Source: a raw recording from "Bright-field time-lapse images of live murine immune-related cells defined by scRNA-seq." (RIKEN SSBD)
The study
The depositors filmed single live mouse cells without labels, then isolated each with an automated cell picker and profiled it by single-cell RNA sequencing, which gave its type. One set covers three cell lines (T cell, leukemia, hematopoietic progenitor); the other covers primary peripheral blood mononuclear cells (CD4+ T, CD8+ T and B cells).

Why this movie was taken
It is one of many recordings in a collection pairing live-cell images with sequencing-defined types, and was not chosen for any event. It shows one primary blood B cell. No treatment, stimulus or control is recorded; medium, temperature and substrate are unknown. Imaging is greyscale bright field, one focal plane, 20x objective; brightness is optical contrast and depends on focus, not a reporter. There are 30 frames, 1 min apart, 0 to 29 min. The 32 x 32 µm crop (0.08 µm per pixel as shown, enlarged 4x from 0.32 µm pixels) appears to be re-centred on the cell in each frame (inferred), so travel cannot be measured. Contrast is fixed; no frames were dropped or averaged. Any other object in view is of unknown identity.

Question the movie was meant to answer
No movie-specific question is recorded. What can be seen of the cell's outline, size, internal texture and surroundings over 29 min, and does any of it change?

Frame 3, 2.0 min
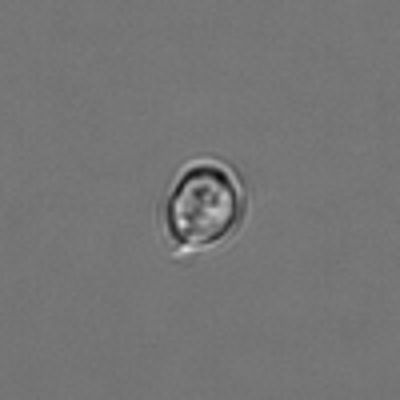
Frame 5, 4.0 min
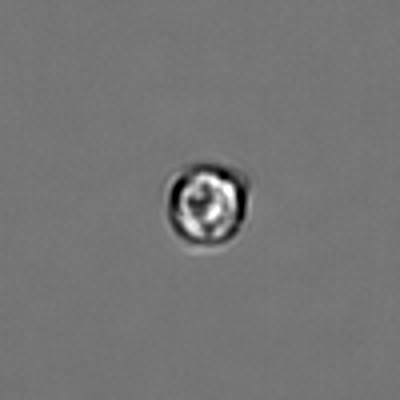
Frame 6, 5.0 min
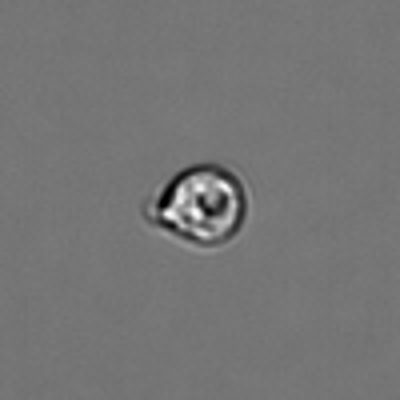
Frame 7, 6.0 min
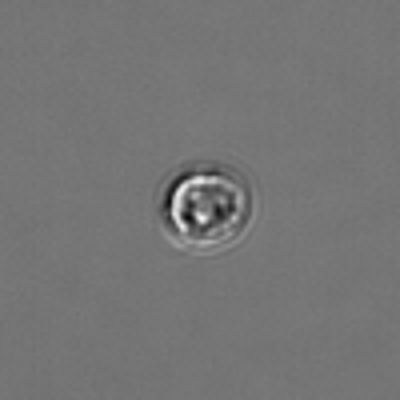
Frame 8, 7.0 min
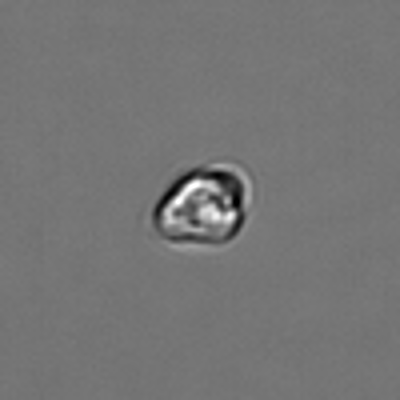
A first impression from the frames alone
Pointed ends mostly face one half of the compass and blunt lobes the other, so the cell may keep a hidden axis through repeated rounding. The notes describe projections at changing sites, but the contact sheets suggest a bias. Pointed or tapered ends lie in the left half of the crop at 1-2, 5, 7, 10-12, 13, 18, 20-21 and faintly 28 min, and the granular extension at 23 min points lower left. Blunt lobes, shoulders or bumps lie in the right half at 0, 7, 13-14, 16, 19, 21 and 25-26 min. At 7, 13 and 21 min both kinds are present together. Exceptions are the cap at 8 min (bottom), the crescent at 9 min (upper left, perhaps the spike's precursor) and the ragged projection at 24 min (right). Nearly round states at 4, 6, 9, 15 and 22 min intervene, so an axis outlasting them would mean the cell remembers a polarity, for example through centrosome position or a lasting cortical or adhesive patch, or reads an outside cue such as flow or a gradient. It would also argue against free rolling. The sorting was done after the fact, successive episodes are not independent, and rotation of the crop is assumed absent.

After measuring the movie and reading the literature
B cell stays put, deforming along one axis
In one movie of one blood B cell that stayed in place for half an hour, pointed ends mostly faced one side and round bulges the other, and the whole cell shifted about 1 micrometre toward its pointed side and back; whether an off-centre attachment, an inner memory or chance caused this was not tested.

What would decide the cause, namely centrosome and adhesion labels, faster frames and more active B cells from the same well, cannot be run here. The claim is limited to one cell.

Lymphocytes that polarise form a blunt leading lobe and a tapered rear. This B cell makes both shapes repeatedly, with nearly round outlines between. The first reader saw pointed ends favour the left and lobes the right, and proposed a hidden axis.

The bias is there, modestly. I scored shuffled, rotated and mirrored frames, having already seen the movie, and swapped two frames, since corrected. All 11 pointed ends lie in the left half (mean 167°) and 12 of 15 lobes in the right half (mean 343°). By episode, p is 0.04 for points, 0.011 for lobes and 0.011 for their separation. Against it: dropping one episode takes the points to p = 0.036-0.105; adding ragged projections to them gives 0.15; pointed angles wander by about 130°; and an automated score agrees in direction only.

A faint background pattern shows how the crops moved. Shifts agree in every triple of frames, and crops are translated, never rotated. Cropping, fourfold enlargement and fixed contrast therefore could not create the bias; no frames were averaged. The one-minute interval can, however, make separate episodes of what is one, or the reverse.

The cell stays within 2.5 µm of its median place, against 0.3 µm crop jitter for a resting cell. Its centroid shifts toward the point in 11 of 11 pointed frames and away from the lobe in 11 of 15 blunt frames. The far edge moves the same way in 11 of 11 pointed frames, so the whole body shifts. That counts against a strict anchor at the opposite edge, which I had favoured.

I infer loose attachment, because round cells in three other movies shift 7-8 µm per minute and one rested 18 min first. Attachment, internal memory and chance remain possible. An outside cue is less likely, but drift on plate 1 could not be measured.

No other movie repeats it (0 of 5), but four of the five cells stay nearly round and the fifth is a migrating T cell. The record analyses no shapes. The nearest paper I opened shows centrosome-biased symmetry breaking in stimulated T cells; reversion to original polarity is reported in neutrophil-like cells. What is left as new is repeated use of a rough axis by one stationary blood B cell.

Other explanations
1. Chance with few episodes, broad halves and after-the-fact sorting. About 30%. For: 6-7 episodes, leave-one-out p up to 0.105 for points, wandering angle, p = 0.15 with ragged ends, automated score not significant. Against: blunt bias survives every leave-one-out (p at most 0.034), and the position result (p = 0.0004) is a second measure, though linked to shape.
2. Internal polarity memory (centrosome, uropod cortex, microtubules). About 13%. For: opposite poles in 5 of 5 frames with both, bias across near-round frames. Against: pointed axis wanders; no marker; at 1 min sampling a round outline need not be an unpolarised cell.
3. External cue (flow, gradient). About 10%. For: common drift toward about 285° in 3 other movies, cause unknown. Against: axis 167°/343° does not match it; the one same-plate active cell points elsewhere. Drift on plate 1 not measurable (plate1_43 registration failed).
4. Optics, crop or processing. About 2%. Rotation excluded. Shading (bright lower rim) is present, and no bead or fixed-cell control exists, but spikes and lobes are outline changes.
The remaining 5% is unassigned.

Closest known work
Nearest opened: PMC12457651 (passages). In CEM T cells after uniform CXCL12, the cortex opens preferentially on the centrosome side (mean angle 59.7°, median 37.5°, 60 cells). Same: a hidden internal axis. Differs: T cell line, stimulus, marker, one polarisation rather than repeats. Left as new: repeated use of a rough axis by one stationary, unlabelled blood B cell, with cause unknown.
PMC8595366 (passages opened): neutrophil-like cells return to their original polarity after a transient stimulus; it cites Prentice-Mott 2016 for directional memory (not opened). Differs: cue, channels, cell type.
PMC9763939 (passages opened): B-cell leukaemia and lymphoma lines under confinement; MEC-1 cells are polarised with uropods and migrate. Differs: malignant, confined; no axis across rounding in the passages read.
PMC7010256 (not opened, abstract only): 10-38% of cultured CLL cells polarise spontaneously.
PMC2808253 (not opened, abstract only): without microtubules T cells lose stable uropods and often bleb with less persistence.
PMC9337749 (not opened, abstract only): review of bleb positioning.

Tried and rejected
- Fixed anchor at the pointed tip: rejected; tips spread 4.1 µm rms and the body moves toward them.
- Fixed anchor at the far edge: not supported; that edge moves too, 11 of 11.
- Crop rotation: rejected.
- Direction shared with the same-plate T cell: not seen (by eye).
- Travel in plate1_43: registration failed.
- 20 px registration in other movies failed for most; a wider masked search worked between neighbouring frames in four (adjacent triples 0.75-0.93).
- Automated tip classes: same direction, not significant.
- Next step toward the lobe: +0.60 µm, 10/14, only suggestive (p = 0.02-0.06, no episode correction).
- My own swap of frames 9 and 30 in scoring: corrected, result kept.

